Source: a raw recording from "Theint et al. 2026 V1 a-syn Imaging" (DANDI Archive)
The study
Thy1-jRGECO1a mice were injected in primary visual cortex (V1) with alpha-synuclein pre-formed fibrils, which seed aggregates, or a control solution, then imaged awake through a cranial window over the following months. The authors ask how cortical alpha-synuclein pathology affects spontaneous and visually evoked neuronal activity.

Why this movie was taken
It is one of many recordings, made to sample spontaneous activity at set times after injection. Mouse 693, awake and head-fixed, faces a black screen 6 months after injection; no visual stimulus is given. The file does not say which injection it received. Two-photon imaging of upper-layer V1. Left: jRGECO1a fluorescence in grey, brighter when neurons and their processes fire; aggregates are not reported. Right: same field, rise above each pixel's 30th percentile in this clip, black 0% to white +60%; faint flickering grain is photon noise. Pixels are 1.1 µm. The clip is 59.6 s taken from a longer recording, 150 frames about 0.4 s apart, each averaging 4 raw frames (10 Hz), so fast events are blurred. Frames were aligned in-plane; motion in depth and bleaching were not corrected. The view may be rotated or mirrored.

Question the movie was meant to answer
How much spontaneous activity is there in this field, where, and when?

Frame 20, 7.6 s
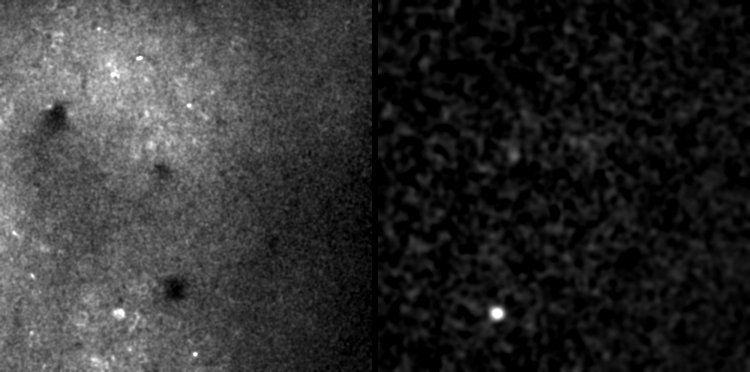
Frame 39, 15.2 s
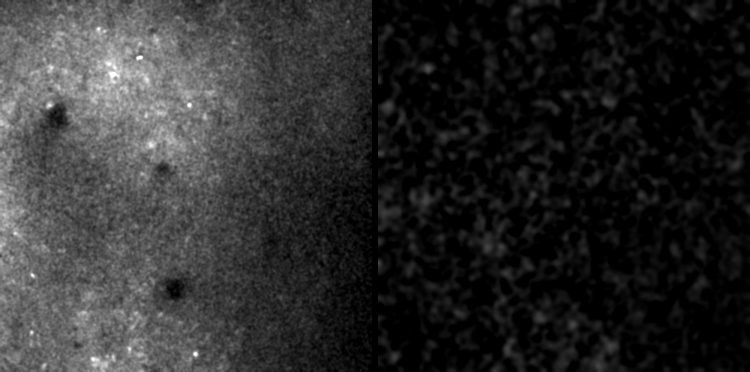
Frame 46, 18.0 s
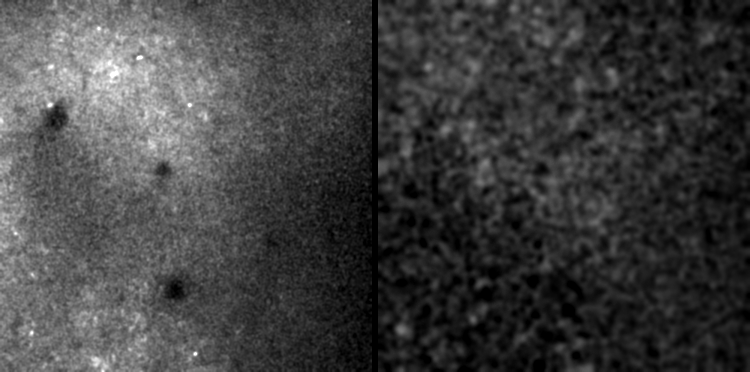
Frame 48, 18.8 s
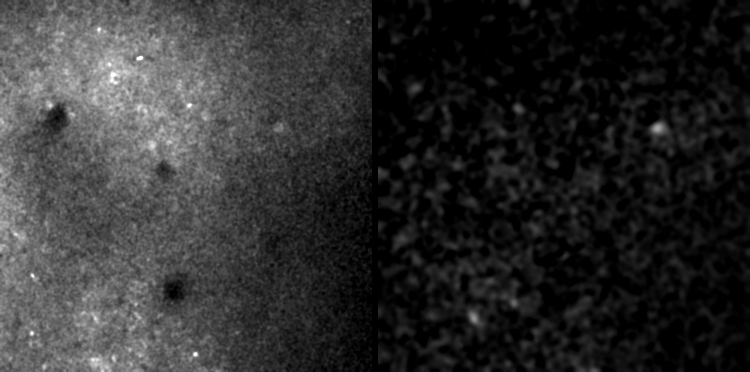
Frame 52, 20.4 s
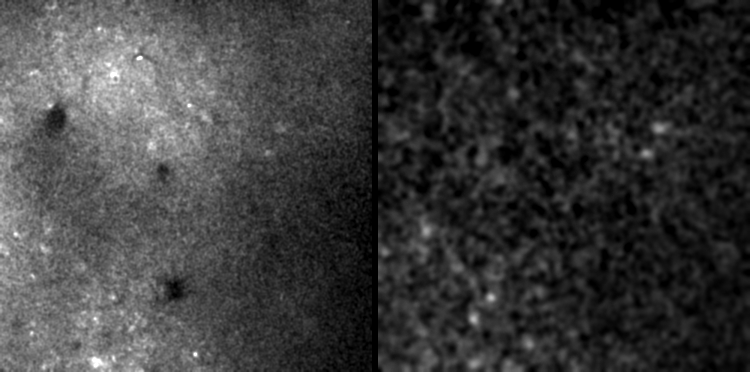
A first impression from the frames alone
Adjacent lower-patch neurons split between quiet periods and active phases. Seen by comparing positions across the contact sheets: the soma nearer the lower vessel lights at 1.6, 7.6, 13.6, probably 50.8, and 54.4 s, all outside the active phases. A separate spot, or two touching spots, slightly further from the vessel lights at 18.4, 18.8, 20.4, 24.0, 24.4, 40.0, 40.4 and 41.6 s, all inside them. The notes call both a lower-patch cell near the lower vessel, so two functional groups may have been merged. The active-phase cell fires even when its own patch's neuropil rises least (24.0, 40.0 s), so it seems to follow the field-wide event. The quiet-period cell joins the local lower-patch rises at 1.6 and 13.6 s. Inference: neighbours in the same neuropil may be wired to different sources, with ensemble membership intermingled.

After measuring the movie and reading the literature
Neighbouring cells differ in following field-wide activity
In one minute of imaging of one mouse, two neurons made 6 of their 7 clear rises during periods when the whole field brightened, while a cell about 15 micrometres from one of them made none of its 7 bouts then; such mixtures are already known in mouse visual cortex, and that cell's absence alone could be chance.

The limits first. Cell A, the 'quiet-period' cell, made 0 of 7 bouts in the active phases, but so sparse a cell would often miss them (p 0.17-0.46). Near neighbours in this field differ in coupling no more than shuffled cells (10 pairs). The cells could not be found in any other clip, and wiring, cell type, running and arousal could not be tested.

What is seen is real. Three cells lie in a row left of the lower vessel: A, B about 15 um away and C about 13 um beyond B. Each flash returns to its own place while the image moves at most 0.4 px. B fired twice, both times in active phases. C had 4 of 5 peaks in them, the other at 0.4 s; under a lower threshold it had 3 of 5. A fired at 1.6, 7.6, 13.6, 33 and 54 s, with weaker rises at 11.6 and 57 s.

Several details of the first reading fail. The bright spot at 1.6 s is mainly a fourth cell, D; the 50.8 s event is below threshold; and lower-patch neuropil at 24.0 and 40.0 s is among its highest values, though below the upper patch.

The difference between the cells is firmer than A's silence. B and C correlate with field-wide activity and A does not. The contrast exceeds all 149 circular shifts at three apertures, with or without neuropil subtraction, and after choosing the largest of 7 near pairs. It still rests on two active phases picked from this clip and is carried largely by B and C.

Against this, event frames show slight blur, with dots dimming 4-14%. A's raw mean is lower inside phases (239.6 versus 253.7); my earlier report had this reversed. With A's bouts removed the gap is 239.6 versus 241.0, and A is brighter in the strongest field-wide frames (249.3), so loss of focus is unlikely. A small subtracted drop (25.5 versus 29.8) could be weak suppression, but D and G show it too.

A's link to the local lower patch is unproven: its biggest bouts occur when that neuropil is nearly flat.

I favour ordinary intermingled variation in population coupling, about 80%. PMC6557841 already reports pyramidal cells in awake mouse V1 ranging from soloists to choristers. Nothing new in principle remains here. The source paper could not be opened, so whether it shows such correlations is unknown. The full recording with running or pupil data would decide whether A is suppressed or only independent.

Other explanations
1. A simply fires sparsely and independently, and only B and C are coupled: not excluded, about 50% for A, and compatible with the explanation above.

2. A is suppressed in field-wide events or belongs to a local lower-patch group (about 15%). For: partial beta -0.57 on upper and +0.85 on lower neuropil; A rises with D at 1.6 and 13.6 s; outside bouts A's subtracted signal is slightly lower inside phases (25.5 versus 29.8 units). Against: unsubtracted non-bout signal is almost equal (239.6 inside, 241.0 outside); D and G show the same small subtracted drop, so it may be imperfect neuropil scaling; A's r with lower neuropil is 0.11 (p=0.28); A's strongest bouts come with lower neuropil at 1-2%.

3. One soma shifted by motion: excluded.

4. Depth motion or blur (about 5-10%). For: in event frames the lower-patch template correlation falls 0.771 to 0.746 and four bright dots dim by about 4-14%; A's whole-clip raw mean is lower inside phases (239.6 versus 253.7). Against: that gap nearly vanishes once A's bouts are removed (239.6 versus 241.0), and in the U>10% frames A's raw signal is higher (249.3); vessel contrast changes little. Correction: my first submission stated the 239.6/253.7 comparison the wrong way round.

5. Neuropil over-subtraction: cannot make the split, which persists unsubtracted. It may add to A's small negative values.

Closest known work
Nearest opened: PMC6557841 (passages). Awake mouse V1 L2/3 two-photon, spontaneous activity; pyramidal cells range continuously from weakly coupled soloists to strongly coupled choristers, and some SST cells are active but uncoupled. Same area, layer, state and kind of result; differs in indicator, identified cell types, pairwise definition of coupling, and no fibril study. Left as new: only this one local example in a possibly fibril-injected mouse, nothing in principle.
PMC13171287 (opened, passages): wide range of population coupling in macaque V1/V4, citing Okun 2015.
PMC4449271 (Okun 2015; tried, not available).
PMC11888233 (opened, passages): dark spontaneous correlations in mouse V1 L2/3 depend on M2 modules, at a larger scale and with histology.
PMC8376248 (opened, passages): spontaneous ensembles in awake mouse V1 L2/3.
PMC5519560 and PMC8643497 (abstracts only): coherent V1 neuropil; cortical dysfunction in an alpha-synuclein model.

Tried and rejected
Single moving soma (rejected). dF/F display artefact (rejected: seen in the left panel). Averaging and excerpting: these cannot make separate cells, but 4-frame averaging hides order within 0.4 s, the excerpt holds only two active phases and so limits every count, and the clip's own 30th-percentile baseline was not used for the contrasts. Two-dimensional imaging leaves out-of-focus light: the field-wide rise appears over three of four vessels (11-13%; lower vessel -0.2%). Re-finding the cells in the mouse's other clips (failed, registration r about 0.1, visibly different fields). Spatial order of coupling (none). Negative near-pair correlations in a check not used, because those annuli included neighbours.

